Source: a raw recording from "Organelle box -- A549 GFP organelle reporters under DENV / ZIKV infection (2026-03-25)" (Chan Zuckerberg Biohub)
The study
Live A549 human lung adenocarcinoma cells, each well carrying one GFP-tagged marker (NPM1, H2BC21, ACTB, SLC3A2 or G3BP1), were imaged in 3D every 6 h on a spinning-disk confocal, in two uninfected wells, a dengue-infected well and a Zika-infected well.

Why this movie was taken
It is one field of a systematic collection, not chosen for an event. For ACTB there are 6 dengue fields (well C3), 8 Zika fields (D3) and 15 uninfected fields (A3, B3); fields of one well may overlap and are not independent replicates. This field is from C3. Left: GFP-tagged ACTB, marking the actin cytoskeleton, as a maximum projection that may not span the whole cell depth; reduced in size, gamma 0.7, fixed contrast, and the brightest parts can saturate. Right: label-free phase, one plane. Scale 0.353 µm per pixel. Four frames, at 0, 6, 12 and 18 h after the first; filming began a few hours after virus was added, dose not given. No channel reports which cells are infected. Cells can move, divide or detach unseen between frames. Bleaching, drift and focus are not corrected.

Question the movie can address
Over 18 h in a dengue-exposed well, what happens, if anything, to cell number, shape and arrangement and to the ACTB signal, and does it differ from uninfected fields?

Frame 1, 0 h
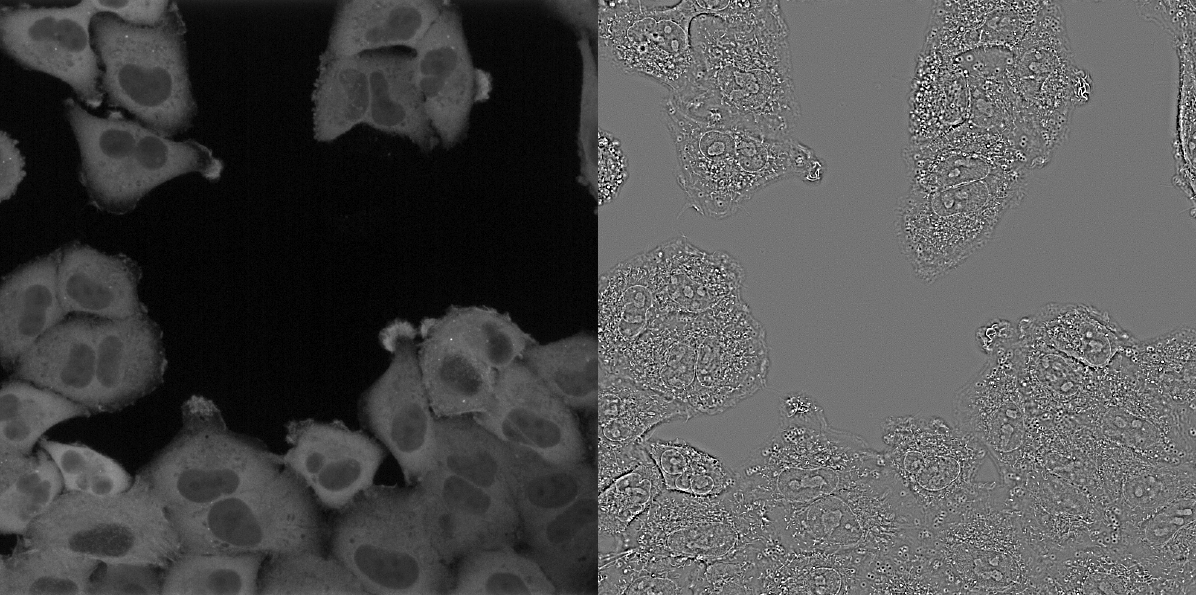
These are A549 cells, a lung adenocarcinoma line that grows as adherent epithelial islands. Their β-actin cycles between soluble monomers and filaments that form the cortex, support cell contacts and push the membrane forward at free edges. Dengue virus enters by endocytosis and builds its RNA replication sites on ER membranes; in other work, infection can alter actin and eventually kill cells. The experiment asks whether cell number, shape or ACTB changes over 18 h in an exposed well, although no marker identifies infected cells.

At this point, a few hours after virus addition, the cells look well attached and spread, with no widespread rounding or blebbing. They form a near-continuous sheet along one side of the field and smaller islands around open substrate. ACTB-GFP is mostly diffuse in the cytoplasm and weaker in nuclei, fitting a large soluble pool and known nuclear actin export, and few stress fibres are resolved. Cells facing the gap concentrate ACTB in ruffled margins and blunt protrusions, probably sites of active filament assembly. Several cells appear binucleate, so nuclei may overcount cells. Phase also shows cells at the tip of one upper island with no detectable ACTB-GFP, probably non-expressing, so the reporter alone would undercount them.

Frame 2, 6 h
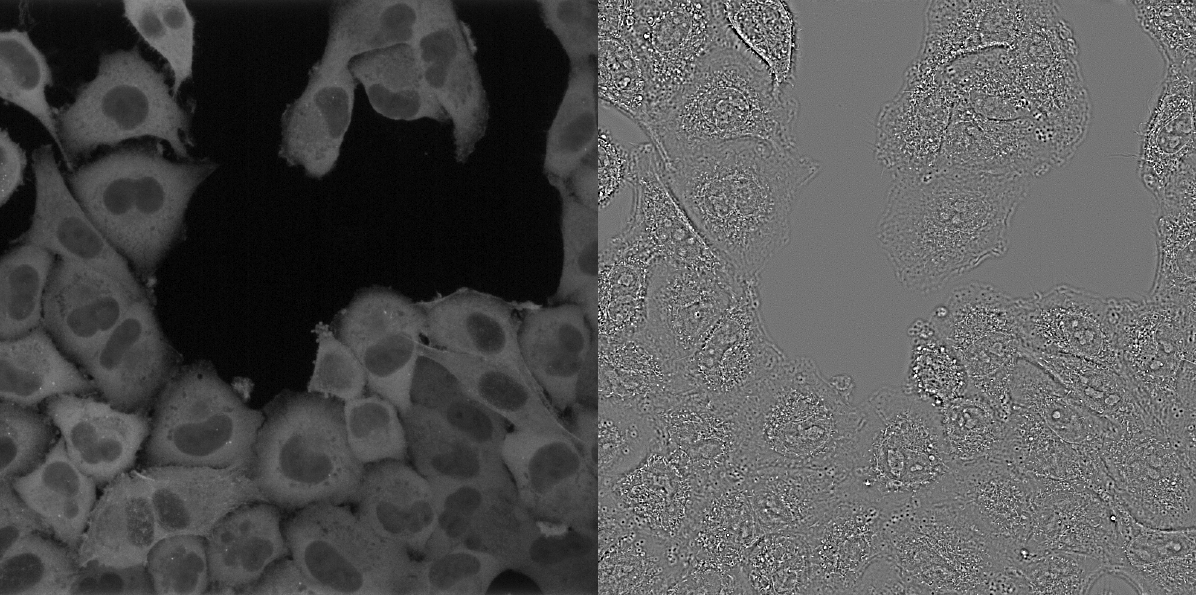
The epithelium is closing its open space: cells along the gap have spread and moved together, so the separate islands on one side now form a continuous border with the lower sheet, while more cells line the opposite bank. Cells cover about four-fifths of the field, up from two-thirds. Actin-driven protrusion at free edges, with new cell contacts behind it, probably drives this. Several ruffled, ACTB-rich protrusions seen at 0 h have gone or shrunk, while broader, flatter margins face the gap, suggesting that ruffling was transient. ACTB otherwise stays mostly diffuse and low in nuclei, with no collapse of the cytoskeleton.

The lower sheet is more crowded, with more nuclei in view. Division, entry from outside the field or both could explain this; six-hour gaps hide which. One small cell at the gap edge is compact and granular in phase, with a knobbly ACTB margin: it may be retracting, stressed or newly divided. Phase still shows an ACTB-negative cell at the upper island's tip, now broadly flattened, so it is attached and spreading, although that does not show whether it is infected. Nothing here yet indicates widespread virus-induced damage; uninfected fields also gain cover over this interval.

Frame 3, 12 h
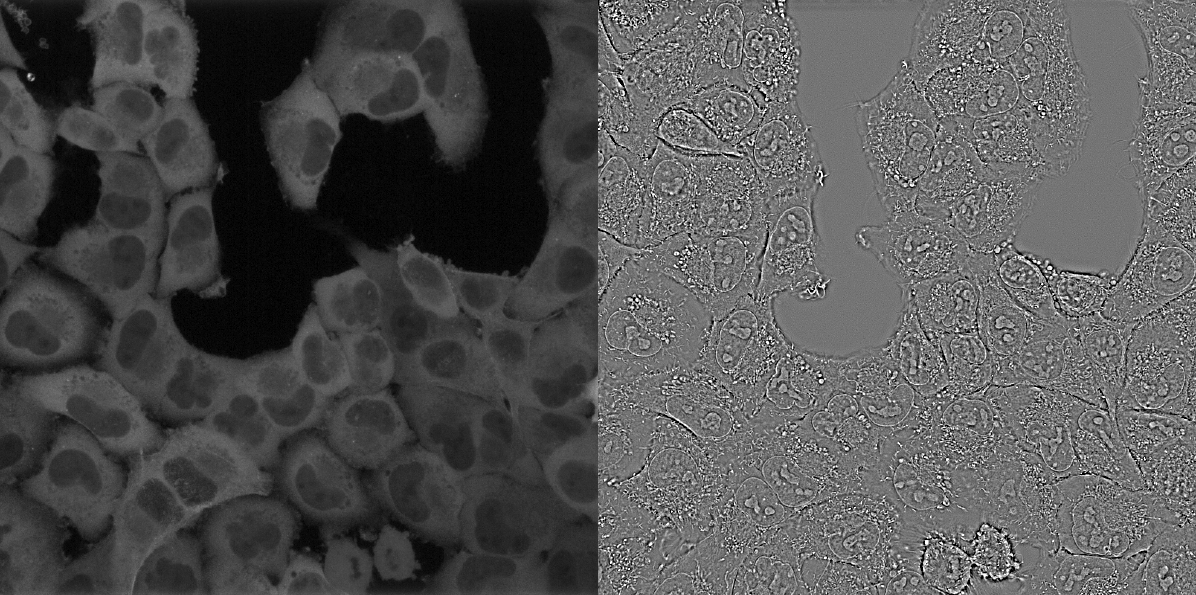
The epithelium keeps closing its gap, and the upper island has now joined the lower sheet. Phase shows that the bridge is largely made of cells with no detectable ACTB-GFP; a weakly expressing cell of the lower sheet reaches into it with a faint ACTB process. Several nuclei lie where one ACTB-negative cell stood out at 6 h, so it may have divided or others moved in. These cells spread and make contacts, so they are probably non-expressers rather than cells that have lost their actin. Another fills an apparent hole among the cells on the left.

Part of the remaining free edge has become a smooth, concave arc spanning several cells. In other epithelia concave edges tend to close by purse-string tension (PMC12527913), but here ACTB rises smoothly inward from the margin with no bright cable; small ruffles persist nearby.

The sheet is more crowded, and division is contributing. Two compact cells with knobbly ACTB margins lie side by side, joined at a narrow waist. Each excludes ACTB from a narrow central patch, clearest as a bar in one, with no rounded interphase nucleus. This fits condensed chromosomes in sister cells late in division, about 13 µm apart, rather than dying cells. Elsewhere ACTB stays mostly diffuse, and nothing shows widespread virus-induced damage.

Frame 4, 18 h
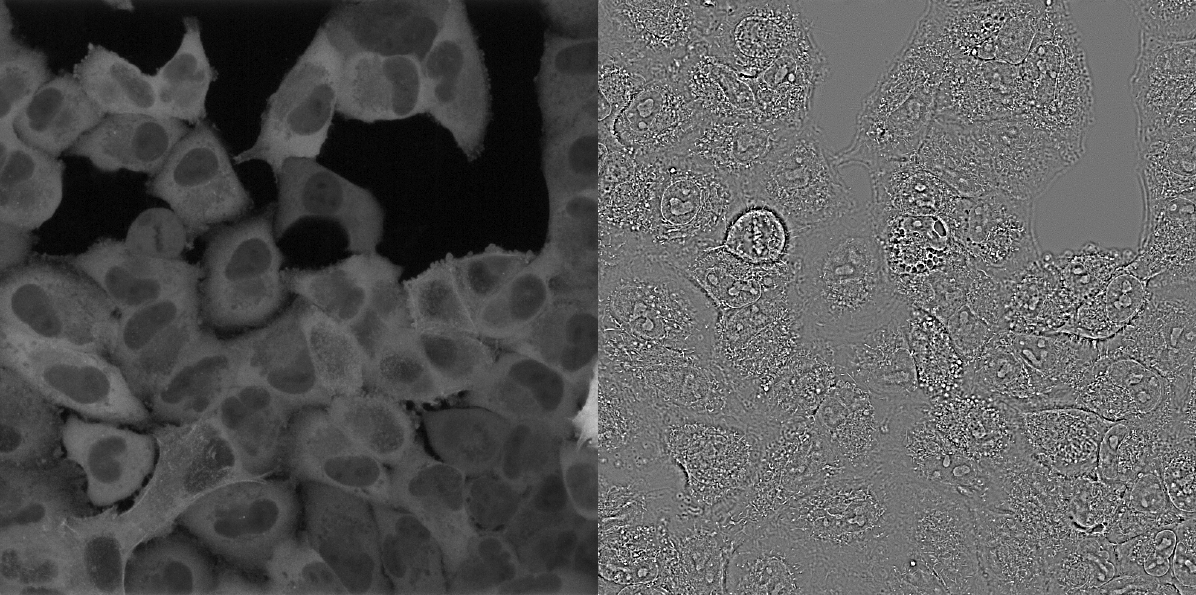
The epithelium has filled the lower bay of the gap while still dividing, and phase now shows cells over about nine-tenths of the field. The smooth arc is gone: ACTB-positive cells occupy that space, including an edge cell that probably moved in from the left bank. A weakly ACTB-positive cell now spans part of the bridge, probably the one that reached into it at 12 h. Phase leaves only a narrow upper cleft and the open area on the right.

One rounded cell is in metaphase. Phase shows its chromosomes aligned in a plate, and ACTB-GFP is excluded from the same bar while filling the rest of the cell, as expected after nuclear envelope breakdown. The dividing pair of 12 h is no longer recognisable; the daughters have probably flattened into the sheet, but detachment cannot be excluded.

An ACTB-negative cell in the bridge is now packed with round, phase-dark vacuoles, mostly 1–2 µm wide with one several times larger, around a nucleus that still shows a nucleolus. It is attached, so it is neither in mitosis nor shed. Nothing like it stood there at 12 h. In other work Zika virus makes cells vacuolate heavily, with ER development, before paraptosis-like death (PMC7508361). A dengue effect is therefore possible here, but drug-like stress or poor local health could also swell endosomes or ER, and this cell's infection is unknown.

ACTB remains mostly diffuse, with no widespread collapse. One long cell in the lower sheet carries a bright ACTB cable along its concave flank, so filaments do assemble locally.

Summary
A549 cells grow as an adherent epithelium. They cycle β-actin between soluble monomers and filaments that push free edges forward and support the cortex and contacts. At 0 h, spread cells formed islands and a lower sheet around open substrate, with ACTB-rich ruffles and blunt protrusions at some free margins. By 6 h, the left-hand islands had joined the lower sheet along broader, flatter margins. By 12 h, the upper island had connected too, through a bridge made largely of cells without detectable ACTB-GFP, while part of the free edge formed a smooth concave arc. By 18 h, cells had filled that bay, leaving a narrow upper cleft and the open area on the right. Cell cover rose from about two-thirds of the field to nine-tenths. Division contributed: a pair of probable sister cells late in division is present at 12 h and a metaphase cell at 18 h, though migration into view probably added cells. ACTB stayed mostly diffuse in cytoplasm and low in interphase nuclei. At 18 h one attached, ACTB-negative cell in the bridge was packed with phase-dark vacuoles.

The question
The movie answers this partly. Cells in view increase, islands merge and free edges advance, while most cells stay attached and spread. Mean ACTB signal in expressing areas is the same at 0, 6 and 18 h and about 15% lower at 12 h, a passing dip that imaging could cause; the nuclear-to-cytoplasmic ratio hardly changes. Four uninfected fields, two from each well, behave alike: cover rises in each from start to end (from 41–78% to 69–96%), cells divide, and ACTB stays diffuse, with ruffles, paired or lobed nuclei and ACTB-dark cells. So growth, closure and these features cannot be credited to dengue. The possible difference is vacuolation: one cell here and several in a second dengue field at 18 h, but no comparable attached cell found in the four uninfected fields. Infected cells are unmarked and there is one dengue well, so this is a lead, not a demonstrated virus effect; a partial or later response could be missed.

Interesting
1. Vacuolated cells appear at 18 h in both dengue fields examined. They could reflect virus-driven swelling of ER, as reported for Zika virus (PMC7508361), or swollen endosomes in a stressed cell. I am confident of the vacuoles, not their cause. Blinded counts in every field, with staining for viral protein and ER and endosome markers, would test this.

2. Cells without detectable ACTB-GFP form much of the 12 h bridge and persist at 18 h. They probably reflect reporter silencing or a mixed line, since they spread normally and also occur without virus. I am confident they exist, not why. Phalloidin staining and genotyping sorted negative cells would test this. The vacuolated cell here is one of them, so ACTB imaging alone would have missed it.

3. The multicellular edge is smoothly concave at 12 h and its bay is filled by 18 h. Contractile tension may have shaped the arc before crawling cells filled it; concave edges elsewhere favour purse-string closure (PMC12527913). This is tentative, as no cable is resolved and six hours separate frames. Imaging myosin every few minutes, with laser cuts or myosin inhibition, would distinguish the two.

